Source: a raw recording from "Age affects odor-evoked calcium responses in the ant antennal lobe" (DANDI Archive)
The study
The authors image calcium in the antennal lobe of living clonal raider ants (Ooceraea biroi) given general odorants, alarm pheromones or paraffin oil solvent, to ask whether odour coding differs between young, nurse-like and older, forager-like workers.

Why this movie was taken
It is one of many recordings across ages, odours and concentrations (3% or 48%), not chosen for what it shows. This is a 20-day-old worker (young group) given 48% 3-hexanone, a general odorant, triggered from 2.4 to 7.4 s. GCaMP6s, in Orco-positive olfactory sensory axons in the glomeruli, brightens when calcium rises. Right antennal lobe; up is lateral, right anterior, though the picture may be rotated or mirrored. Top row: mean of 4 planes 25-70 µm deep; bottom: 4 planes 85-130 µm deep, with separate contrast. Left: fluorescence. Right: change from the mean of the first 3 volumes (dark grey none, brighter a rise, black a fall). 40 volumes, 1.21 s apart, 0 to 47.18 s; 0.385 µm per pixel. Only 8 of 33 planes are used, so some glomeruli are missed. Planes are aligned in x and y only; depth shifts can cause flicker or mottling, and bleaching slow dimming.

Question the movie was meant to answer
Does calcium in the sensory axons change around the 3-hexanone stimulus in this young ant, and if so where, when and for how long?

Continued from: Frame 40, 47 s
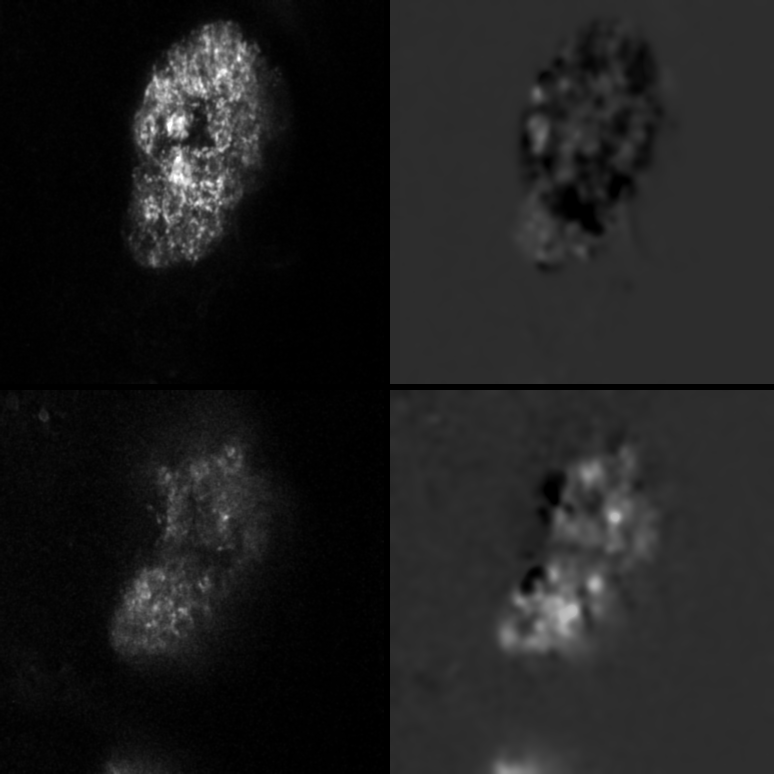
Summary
Odorant receptors opened by 3-hexanone make antennal sensory neurons fire, and calcium entry at their axon terminals drives transmitter release in the antennal lobe. GCaMP6s reports this input. The terminals were near rest until about 2 s. At 3.6 s, a rounded deep glomerulus was faintly outlined amid small gains and falls that suggest slight movement. From 4.8 s it brightened clearly, and the rise spread through both deep territories in similar steps during the stimulus and just after closure. The deep terminals peaked near 10.9 s, about 3.5 s after the valve closed, at 2.8 times rest. Some shallow terminals also rose, mainly at the lower end, while central ones showed patchy falls.

At 14.5 s about nine tenths of the deep rise remained, at 20.6 s nearly two thirds, and half by about 25 to 27 s. Lingering odour or continued firing probably sustained it. A sudden displacement interrupted the readout at 31.5 s and largely reversed by 33.9 s, and the decline continued on either side of it. By 47.2 s the deep terminals were still about 20% above baseline. Tissue beyond the lobe, probably the other antennal lobe, rose and fell on a similar course.

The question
Yes: calcium very probably rises in the sensory axons of many deep glomeruli, most strongly in and around the rounded one in the lower territory. The rise is convincing from 4.8 s, largest near 11 s and half gone some 18 to 19 s after closure. A paraffin-oil trial of the same ant showed no deep rise, although that ant moved during its baseline. Another 3-hexanone trial of this ant lit the same rounded glomerulus, and trials of two other young ants gave broad deep rises that fell to half at similar times. Propionic acid gave no such rise in a different ant, which hints at odour selectivity without proving it. Shallow responses are less certain apart from the lower end. The exact end is unresolved because residual displacement limits the late frames, and most planes are missing.

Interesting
1. The rounded glomerulus is brightest in a rim from 4.8 s, and the rim is still visible at 26.6 s. Its sensory terminals may be concentrated in an outer shell, as in honeybees (PMC4148592), leaving the core to other neurites. Confidence is high for the rim but low to moderate for the wiring; immunostaining or electron microscopy of sensory axons and projection neurons could test it.

2. The response grows for seconds after valve closure and fades over tens of seconds, much longer than the 5 s stimulus. The strongest glomerulus stands out late mainly because it rose most; its decline is only slightly slower than its neighbours'. A shared cause such as odour lingering at the antenna therefore seems likelier than separate persistent firing in each group. Confidence is moderate; measuring odour clearance while recording antennal neurons would separate these.

3. Compact shallow falls persist beside rising terminals. Local interneurons might suppress neighbouring axons, or odour might reduce receptor firing. Confidence is low: shallow falls also occur in the paraffin-oil and propionic acid trials, where deep terminals do not rise, so displacement and bleaching seem likelier. A calcium-insensitive reference fluorophore would reveal displacement; GABA-receptor blockers would test inhibition if the falls survived correction.

